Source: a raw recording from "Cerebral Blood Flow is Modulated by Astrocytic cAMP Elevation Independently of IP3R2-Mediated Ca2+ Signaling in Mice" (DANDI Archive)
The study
Astrocytes wrap the brain's blood vessels. The authors ask whether a rise in astrocyte cAMP changes vessel diameter, and whether this needs calcium release through the IP3 receptor type 2. bPAC, a bacterial enzyme that makes cAMP under blue light, was expressed in mouse cortical astrocytes by AAV.

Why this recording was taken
It is one of several that follow astrocyte cAMP and calcium together around blue-light stimulation; it was not chosen for what it shows and may be uneventful. Male C57BL/6j mouse, 11 weeks, somatosensory cortex (session label: region 2); whether awake or anaesthetised is not stated. Two-photon imaging of one field in two channels. Left: Pink Flamindo, brighter when cAMP rises. Right: GCaMP, brighter when calcium rises. The clock runs 0 to 149, but each 'second' is one stored frame; the true interval is unknown. Both channels go dark at 39 to 41, probably detector shielding during the blue pulse, whose time is not stored. Shown are frames 1-150 of 200, downsized and smoothed, with a fixed contrast per panel and no motion or bleaching correction. Grain and fine ripples are detector noise. Scale not recorded; orientation may be rotated or mirrored.

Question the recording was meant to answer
Does astrocyte cAMP or calcium signal change after blue light compared with before, and if so where and when?

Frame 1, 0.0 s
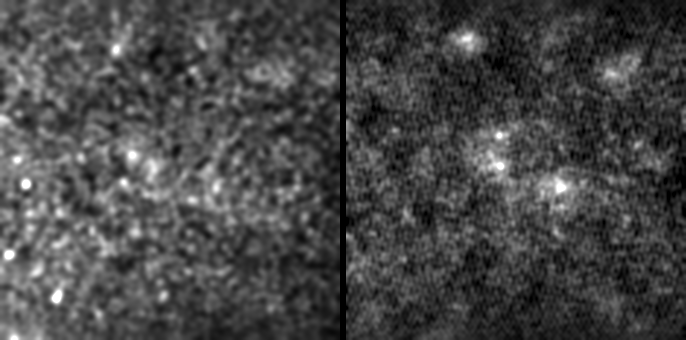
Astrocytes in the mouse somatosensory cortex fill the tissue between neurons with fine processes and press endfeet onto blood vessels, so their internal messengers are well placed to influence vessel tone. Their cAMP normally rises when Gs-coupled receptors, such as those for noradrenaline or adenosine, drive adenylyl cyclase, and falls as phosphodiesterases break it down. Their calcium rises largely when IP3 opens type 2 IP3 receptors on the endoplasmic reticulum, especially in the cell body. Here bPAC bypasses the receptors: blue light should make cAMP directly, testing whether cAMP alone changes and whether calcium follows.

Before the pulse, the tissue appears to be at baseline, though one frame cannot show whether calcium is steady or caught mid-event. GCaMP is brightest in a few separate patches, probably astrocyte cell bodies with their thick proximal processes, over a dim background probably from fine processes. Two lie close together near the middle of the field, the nearer-to-centre one holding two bright spots. Pink Flamindo is weak and diffuse, as expected with low resting cAMP, but brightness also depends on expression. Its sharp puncta are more likely sensor aggregates or autofluorescent lipofuscin than local cAMP. No vessel or endfoot can be identified with confidence.

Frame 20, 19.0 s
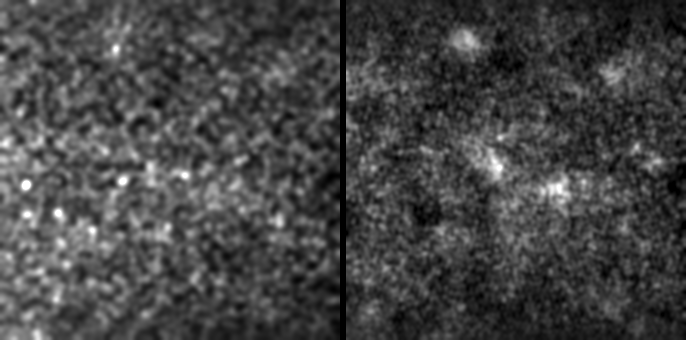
The astrocytes stay at rest before the pulse: neither messenger shows a sustained rise, and no calcium wave passes between cells. The same GCaMP patches persist in place, which fits cell bodies that hold more sensor or slightly higher resting calcium than the surrounding fine processes. Within the central patch, the upper of the two bright spots is weaker in the last few frames, and the patch toward the upper right also dims slightly. These could be small local calcium fluctuations, but a slight focal shift would look the same, and the changes are close to the frame-to-frame flicker.

Pink Flamindo stays weak and diffuse, so there is no sign that imaging alone is driving bPAC, although a small steady activation could be hidden in this noise. A crosshatch that ignores cell outlines covers it briefly, clearest at 17, and is probably electrical interference that says nothing about cAMP. One punctum persists throughout, consistent with an aggregate or lipofuscin, but several others come and go, so the earlier reading should not cover them all: some are probably noise, interference or objects drifting through focus.

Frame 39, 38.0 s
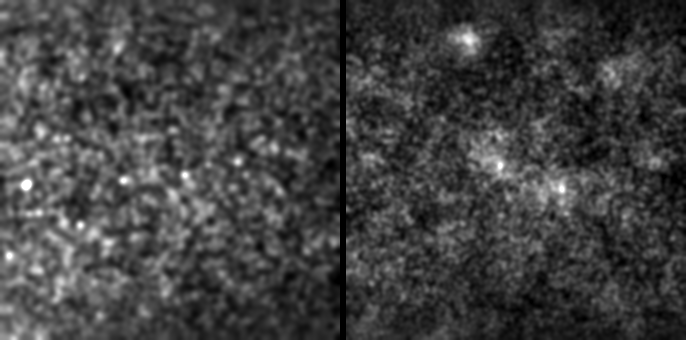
The astrocytes reach the blue pulse still at rest, with neither a lasting cAMP rise nor a calcium event spreading between cells. The upper spot of the central GCaMP patch is clear again at 22 to 25 and at 35, and weak at 32 and 38, while the upper-right patch brightens at 22 and fades again. The earlier dimming was therefore not a lasting fall. Either brief calcium fluctuations or tissue moving slightly in depth could produce this, and the recording cannot separate them. Averaged over the field, both sensors now sit about 7% below their first ten frames, which fits slow bleaching or drift better than a parallel fall in both messengers.

Pink Flamindo remains diffuse, giving no evidence that bPAC is making cAMP before the pulse, although the crosshatch interference returns at 24 to 26 and 35 to 37. Two puncta near the middle vanish in some frames and return at the same sites, so they are probably fixed aggregates or lipofuscin passing in and out of focus, rather than noise or drifting objects as I suggested for some puncta. The comparison after light should rest on the diffuse Pink Flamindo signal and on GCaMP changes that outlast this flicker.

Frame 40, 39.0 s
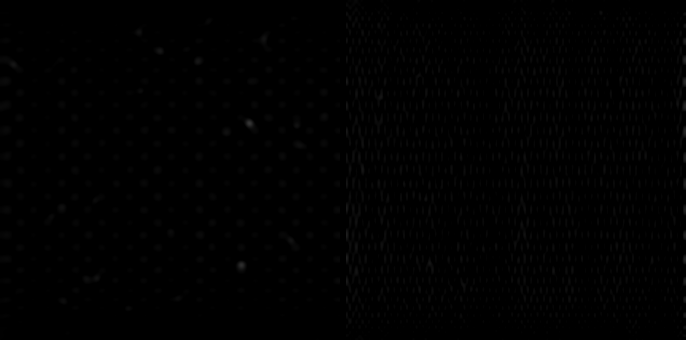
The astrocytes are probably receiving the blue light now, but neither sensor can report their response. Pink Flamindo and GCaMP vanish together between one frame and the next, and only a faint regular pattern and scattered specks of detector background remain. Such a simultaneous loss fits shielded detectors, not a fall in both messengers.

In other work, blue light absorbed by bPAC's flavin switches on its cyclase within a fraction of a second, so it converts ATP to cAMP, and the enzyme stays active for some seconds after the light ends. If expression here is sufficient, cAMP should be building up unseen and might outlast the gap, depending on how fast phosphodiesterases remove it. A brief calcium release could begin and end within the gap. When signal returns, an instant Pink Flamindo jump needs caution, since related mApple-based sensors can brighten directly under blue light; a gradual, lasting rise would be better evidence for cAMP.

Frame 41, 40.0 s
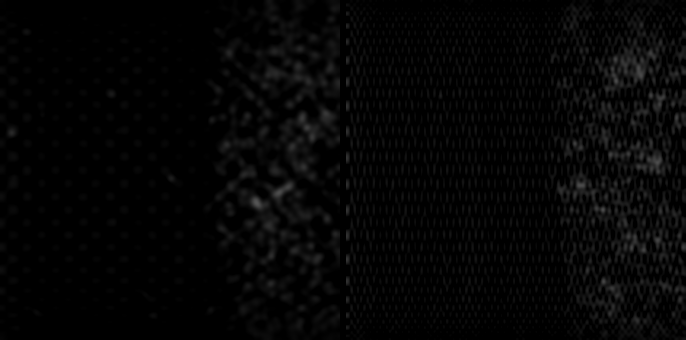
The astrocytes' response to the light still cannot be read, because only a strip along one side of the field has returned, and only faintly. The strip starts at nearly the same straight edge in Pink Flamindo and GCaMP and cuts across the tissue regardless of cell outlines. A cAMP rise or calcium wave would follow cells and their territories and would be unlikely to match in both sensors, so this is probably the detectors being unshielded for part of the scan.

Within the strip, GCaMP shows brighter patches at their pre-light sites, including the upper-right one, so these presumed cell bodies are still in place. With so little light collected, the small Pink Flamindo spots here may be noise. Both sensors are far dimmer than before the pulse, which reflects reduced light collection rather than falling messengers. GCaMP has recovered relatively more than Pink Flamindo, which would fit calcium that is already raised, but the two detectors may simply recover differently. bPAC may already be raising cAMP, but this frame neither supports nor excludes it.

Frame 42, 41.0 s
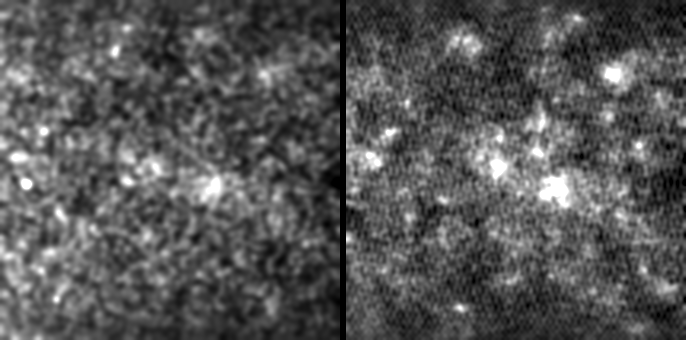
The astrocytes have raised their calcium across the whole tissue during the gap. Both sensors are back over the full field, and GCaMP averages about 1.8 times its pre-light level, where the earlier flicker of this average was only a few percent. The rise includes the fine processes between the cell bodies as well as the lower central and upper-right cells, which roughly double, while the upper patch gains only about a quarter. The cells lie at their pre-light positions, and a small depth change should not brighten so much tissue at once, so a real calcium elevation is the better reading. Its onset is hidden, so no wave can be followed. cAMP from bPAC could have sensitised IP3 receptors, since in other work PKA enhances release through the type 2 receptor (PMC5471599); arousal by the visible light, acting through noradrenaline, could also do it.

Pink Flamindo is about 14% brighter on average, with a broad bright patch over the lower central cell. Early cAMP is possible, but GCaMP light leaking into this channel would brighten the same places, and related mApple-based sensors can brighten for hundreds of milliseconds after blue light (PMC11095934). One frame cannot separate these.

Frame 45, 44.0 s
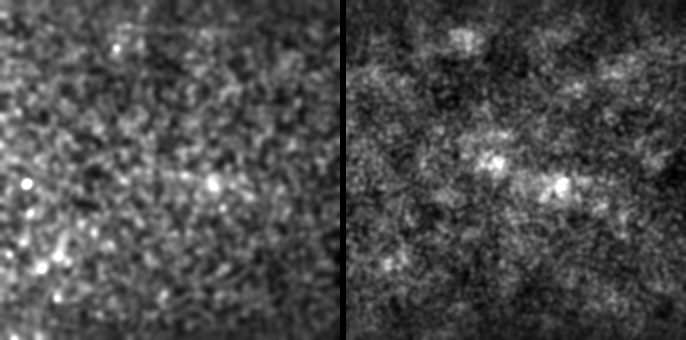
The astrocytes go through a brief, tissue-wide calcium elevation after the light and are already clearing it. Average GCaMP peaks at 42, at about 1.9 times the pre-light level, and falls to about 1.6 times at 43 and 1.25 times at 44, in cell bodies and fine processes alike. Cells differ in timing: the upper-right cell is highest at 41 and 42 and nearly back by 43, whereas a lower-left patch is brightest at 42 and 43, at about 2.6 times. No front moves from cell to cell, so a common trigger with different local delays fits better than spread between neighbours. Store release through IP3 receptors followed by SERCA reuptake would give this rise and fall. The cells stay in register, so movement is a weak explanation.

Pink Flamindo rises too, by about a fifth at 42, mostly where GCaMP rises. The proportion between the two is about the same as at rest, so bleed-through from GCaMP probably explains most of this peak. At 44, however, diffuse Pink Flamindo is still about 14% up while GCaMP has lost most of its rise, and the lower central cell stays bright. That leaves room for a small cAMP increase, or for the sensor or detector recovering slowly from blue light.

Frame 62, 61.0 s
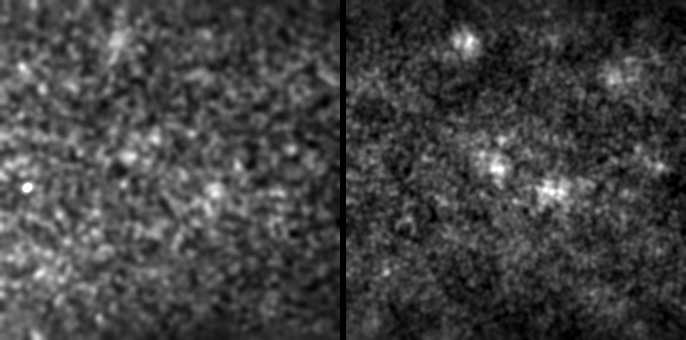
The astrocytes return to resting calcium, while a weak cAMP signal may linger longer. Average GCaMP is only about 9% above its pre-light level at 45 and back to it by 47, and the lower-left patch has faded by 46. Thereafter the presumed cell bodies only flicker and no new wave appears. This fits calcium being pumped back into stores in cell bodies and fine processes together.

Diffuse Pink Flamindo stays about 8 to 11% above its pre-light level from 45 to 49, after GCaMP has largely recovered, and then comes within a few percent from 50. Over the lower central cell, Pink Flamindo averages roughly a fifth above its pre-light level until about 58, although single frames flicker. Bleed-through cannot explain a rise that outlasts GCaMP, so leftover cAMP made by bPAC and then removed by phosphodiesterases is a candidate. The evidence is weak: the diffuse level is no higher than at the start of the recording, crosshatch interference covers 48 to 51, and slow recovery of sensor or detector from the light would look similar.

One Pink Flamindo punctum without a clear GCaMP partner stays almost fixed, probably an aggregate or lipofuscin, so the tissue is steady sideways.

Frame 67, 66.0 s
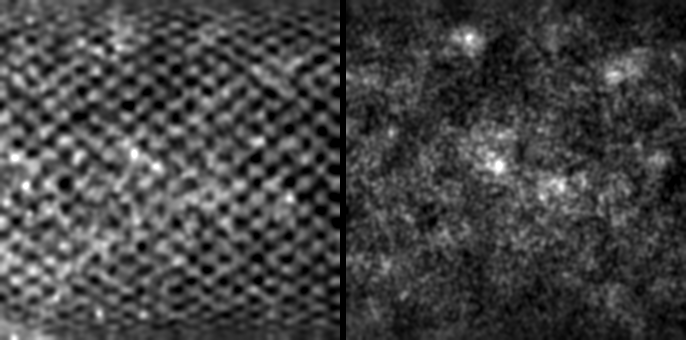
The astrocytes stay quiet, with no lasting cAMP rise and no calcium signal spreading between cells. The crosshatch that covers Pink Flamindo from 64 ignores cell outlines and is absent from GCaMP, so it is the same probable electrical interference as before the light and at 48 to 51. It says nothing about cAMP, but while it lasts it could hide a small diffuse rise.

GCaMP changes only within individual cells. The lower central cell body, bright at 61 and 62, softens and is weaker by 66, while the upper-right patch strengthens at 66. Opposite changes argue against bleaching or a shared calcium response. Small independent calcium fluctuations could explain them, as could a slight tilt or depth shift, and both remain close to earlier flicker.

The steady Pink Flamindo punctum persists but shrinks at 66, probably from a small depth change or the interference, so it still fits an aggregate or lipofuscin.

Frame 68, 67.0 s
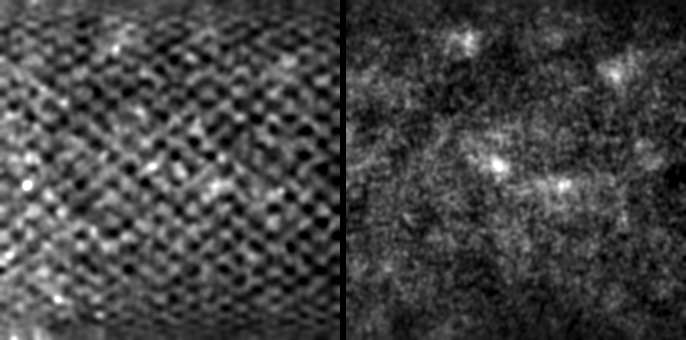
The astrocytes remain quiet, and one more frame adds no cAMP or shared calcium response. GCaMP persists in the same presumed cell bodies: the central pair looks slightly more compact and the upper patch slightly softer, while the processes between them stay dim. The upper-right patch brightens a little further, to about a quarter above its level before the light, its highest since the brief phase after it. A small calcium event confined to that cell is possible, but the change is barely beyond its flicker, and nothing passes to its neighbours.

Pink Flamindo changes most where the interference pattern has shifted, which reports nothing about cAMP. The steady punctum near the field's edge is large and bright again, so its shrinkage at 66 was temporary and probably came from the interference or a small depth change, consistent with an aggregate or lipofuscin. Of two spots near the middle at 66, one is lost and the other is stretched along the pattern, so small spots should not be read as local cAMP here. A weak diffuse rise could still be hidden.

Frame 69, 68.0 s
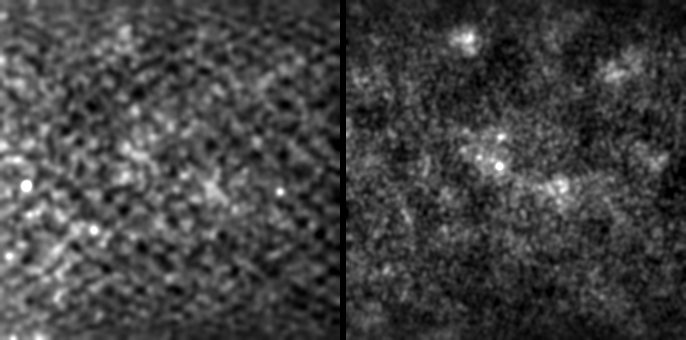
The astrocytes stay quiet, and the partial easing of the interference gives a slightly better look at Pink Flamindo without revealing a cAMP rise. A faint, branched patch lies over the lower central GCaMP cell body, and a looser one over the upper central cell. The lower site was already bright at 67, so the pattern's fading probably uncovered it. Sensor-filled cell bodies at resting cAMP would look like this, as would GCaMP bleed-through, and the signal between cells does not rise.

GCaMP again shows both bright spots in the upper central cell, while the upper-right patch becomes more diffuse. The upper spot has come and gone since before the light, so its return is no evidence of new IP3-driven release, and neighbouring cells do not follow.

The steady punctum persists. The stretched spot near the middle is lost as the pattern weakens, supporting interference there, whereas a sharper punctum toward the lower left was faintly present at 67 and is probably a fixed aggregate or lipofuscin.

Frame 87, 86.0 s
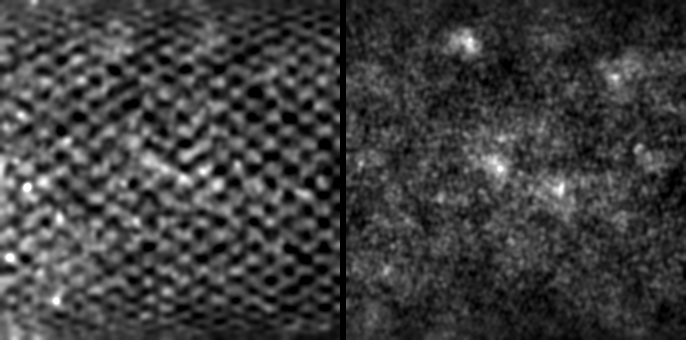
The astrocytes stay quiet, and the interference is now largely absent from Pink Flamindo at 71 to 80, making this a better test for cAMP. No sustained diffuse rise emerges, so a large cAMP increase persisting to this point is unlikely; a small, brief or earlier one remains possible. The pattern starts returning at 83 and is strong at 86, limiting the reading again.

GCaMP keeps marking the same presumed cell bodies, without a calcium wave or growing activity in the processes. The lower central cell is compact at 74, looser at 77 and 80, then compact again. Its Pink Flamindo spot also sharpens at 74 and is gone by 77, so a shared depth change or bleed-through explains this as well as a messenger pulse.

The steady punctum nearly disappears at 74 with little interference present, then returns in place. This favours a small depth change, or noise, for its flicker, and still fits an aggregate or lipofuscin.

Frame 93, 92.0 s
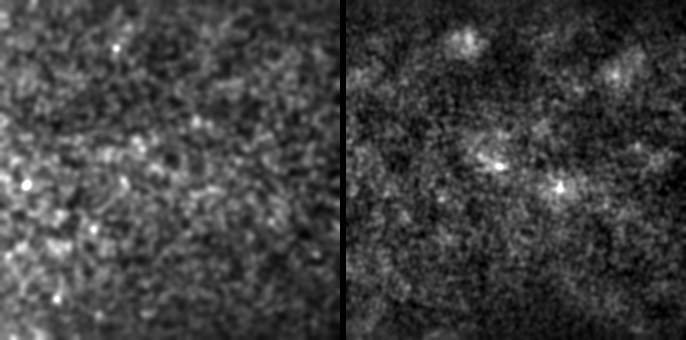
The astrocytes stay quiet as the interference fades at 90 and Pink Flamindo becomes readable again at 91 and 92. No broad cAMP rise has been hidden behind the pattern: diffuse signal between the cells stays weak, as in the earlier clear stretch. A small increase, or one that has already ended, remains possible.

GCaMP marks the same presumed cell bodies, with no spread between them. In the upper central cell, the upper spot is clear at 91 and faint at 92, repeating its pre-light flicker. The lower central cell is sharpest at 92, but only within its usual range. Pink Flamindo shows a small spot there at 88 to 90, which loosens at 91 and is lost at 92. That mismatch makes bleed-through or a shared depth change a less complete explanation than at 74, although noise would suffice and a lasting cAMP response would not vanish so quickly.

The steady punctum nearly disappears at 89, then returns in place, still fitting an aggregate or lipofuscin.

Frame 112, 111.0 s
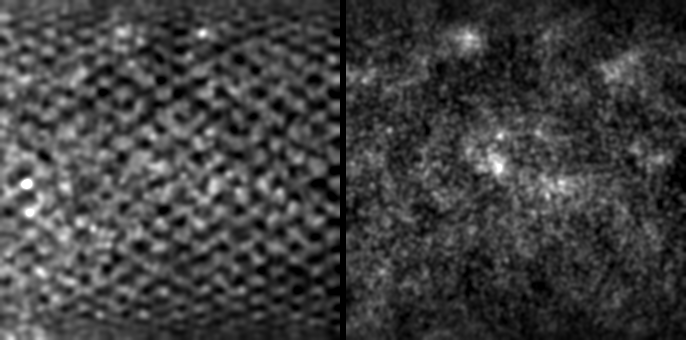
The astrocytes stay quiet, with neither a diffuse cAMP rise nor a spreading calcium event. Pink Flamindo remains weak between the cells from 95 to 108, mostly free of interference, before the pattern returns strongly at 111. A late, slow cAMP build-up large enough to see is therefore unlikely.

The one cell-related feature in Pink Flamindo is a small patch over the upper GCaMP cell body, clearest at 108. A punctum sat there at 92 and 98, and GCaMP is bright at the same site, so bleed-through, sensor content or depth explains it as readily as local cAMP.

GCaMP in the lower central cell is compact at 98 and looser from 102, while the upper central cell regains its second spot at 105 and 111, both within the earlier range. The raised GCaMP background at 105 carries a fine ripple, so it is not good evidence of calcium in the processes.

The steady punctum is lost at 102 and back by 105, again fitting a fixed aggregate or lipofuscin. A short line appears nearby at 108, possibly a fine process, but one frame cannot show a response.

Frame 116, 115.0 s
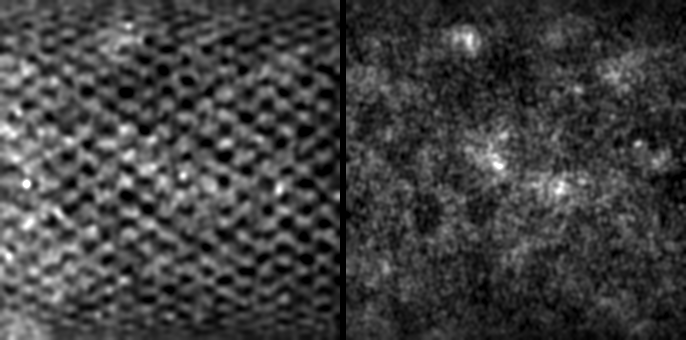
The astrocytes remain quiet in calcium, while the strong interference leaves Pink Flamindo unable to show whether diffuse cAMP has changed slightly. GCaMP stays centred on the same presumed cell bodies. The upper central cell loses its distinct second spot after 111, and the lower central cell is loose at 114 and compact again at 115, both within earlier flicker. No signal passes between cells.

A small, weak GCaMP spot recurs at one site beside the upper-right patch from 112 to 115. It could be a brief local calcium rise in a process, since in other work astrocyte processes can signal without the cell body, partly without IP3R2. A process coming slightly into focus, or noise, is at least as likely. A sharper spot near the right-hand cell at 115 is in one frame only.

The steady Pink Flamindo punctum persists, still fitting an aggregate or lipofuscin. Its neighbour, clear at 111 and 112, then loses its compact form, so it is not a reliable cAMP signal.

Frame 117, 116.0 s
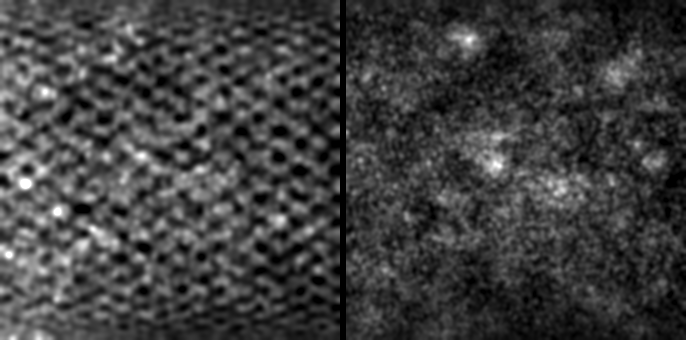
The astrocytes stay quiet: calcium does not spread between cells, and Pink Flamindo gives no sign of a broad cAMP rise, although interference still limits that reading. GCaMP in the lower central cell loosens again, while the upper-right patch and right-hand cell look slightly fuller. These small opposite changes fit independent fluctuation, depth shift or noise better than a shared response to light.

The weak GCaMP spot beside the upper-right patch is no longer distinct, so it shows no growing process signal. The sharper spot near the right-hand cell leaves a faint trace at its site, so it may be a real structure rather than single-frame noise, but it is fading.

As the pattern eases near the middle, a faint Pink Flamindo patch lies over the lower central cell, as at 68, probably resting sensor or bleed-through. The steady punctum's neighbour is compact again where a short streak lay at 115, suggesting a fixed object distorted by interference, not pulsing cAMP.

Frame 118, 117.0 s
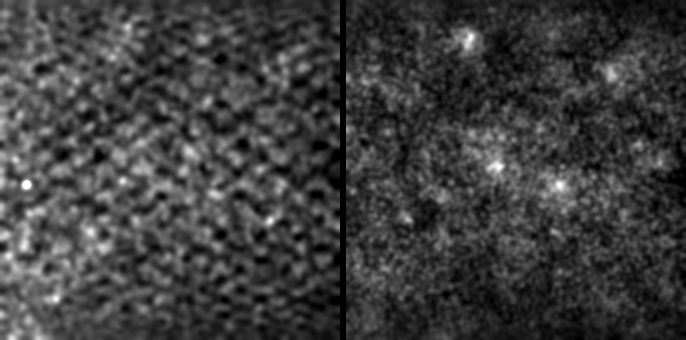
The astrocytes stay quiet: no calcium signal passes between cells, and Pink Flamindo shows no broad cAMP rise as the interference weakens. GCaMP becomes compact and bright in the lower central cell, while the right-hand cell fades and the upper-right patch shrinks. Brief independent calcium fluctuations could do this, but these cells have already varied as much, so depth shift or noise remains enough.

The faint Pink Flamindo patch over the lower central cell is no longer distinct, although GCaMP there has sharpened. Such a patch is only slightly brighter than the noise of single frames, so its loss in one frame neither supports a local cAMP fall nor excludes resting sensor or bleed-through.

The steady punctum persists in place, still fitting an aggregate or lipofuscin. Its neighbour disappears as the pattern eases, so interference distorting a fixed object, my explanation at 116, is not enough; a depth change, a moving object or noise may contribute.

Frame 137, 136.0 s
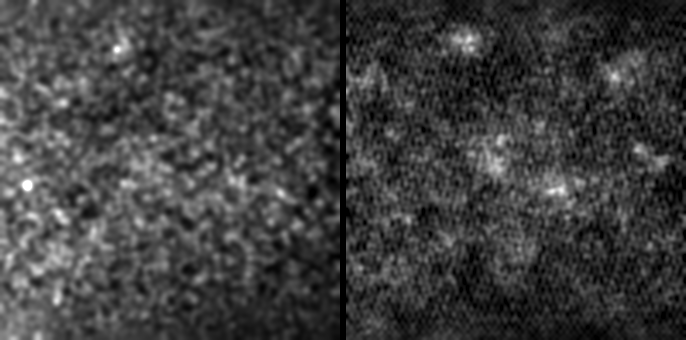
The astrocytes stay quiet, and this is one of the clearer stretches for judging late cAMP: Pink Flamindo is largely free of interference from 120 to 136, yet its diffuse signal between the cells does not build up. A large delayed rise is unlikely, though a small one, or one already removed by phosphodiesterases, remains possible.

Calcium still does not spread between cells. The upper-right GCaMP patch is fuller at 123 and 126, dims at 130 and recovers, while the right-hand cell forms a loose ring at 133 and separate spots at 136. Local fluctuations or small depth changes fit both. A faint GCaMP patch below the central pair at 136 coincides with a fine ripple, so it is weak evidence of activity.

A Pink Flamindo punctum recurs beside the upper GCaMP cell body, weakening at 130. Another, faint at 117 and 120, is bright at 133 and nearly lost at 136. Their fixed sites suggest aggregates or lipofuscin changing focus, not cAMP pulses.

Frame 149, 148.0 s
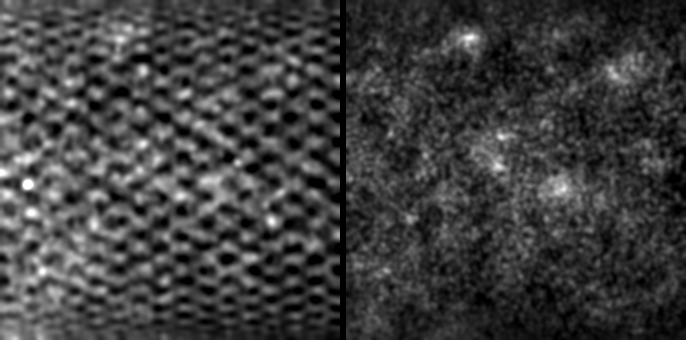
The astrocytes remain quiet: no calcium signal spreads between cells, and diffuse cAMP signal does not build up before interference returns to Pink Flamindo at 144 and dominates by 146. GCaMP varies cell by cell. The upper central cell loses its second spot and regains it at 148, the lower one dims at 142 and recovers, and the right-hand cell fades. Small calcium fluctuations, depth shifts or noise all fit, as before. Averaged over the field, GCaMP is now about 7 to 9% below its level just before the light and Pink Flamindo a few percent below, which fits slow bleaching.

Pink Flamindo shows a faint patch over the lower central cell from 138 to 142, with little interference, and over the upper-right cell at 140. Resting sensor in these cell bodies, or bleed-through from GCaMP, is probable, though noise remains possible. The steady punctum persists.

The tissue-wide GCaMP rise at 41 to 44 remains the only clear response. The small Pink Flamindo excess that outlasted it in the lower central cell and, more briefly, between cells is at best a weak cAMP signal. This recording cannot test whether IP3R2 is needed.

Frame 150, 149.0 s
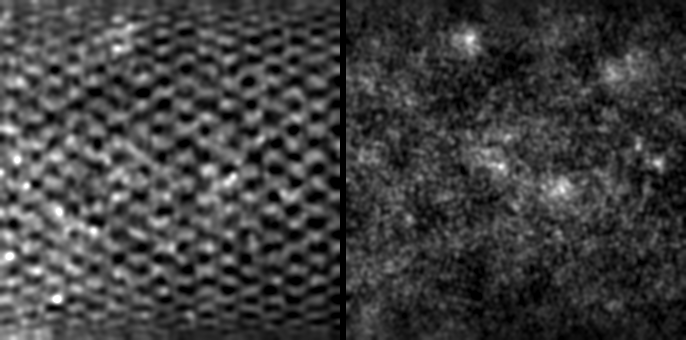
The astrocytes end this stretch as they spent most of it, with no calcium signal passing between cells and no readable cAMP change, since interference still covers diffuse Pink Flamindo. The right-hand cell, faded at 148, shows two separate GCaMP spots again, much as at 136, so its fading was not lasting. The upper central cell loses its second spot while the lower one barely changes. Brief calcium release in single cells could do this, but so could small depth shifts or noise, and one frame cannot separate them.

Pink Flamindo keeps a patch over the upper GCaMP cell body in both frames despite the shifting pattern, probably resting sensor or bleed-through. The steady punctum shrinks almost in place, still fitting an aggregate or lipofuscin. Several new bright spots near it have no clear GCaMP partners and are probably interference or noise, not local cAMP.

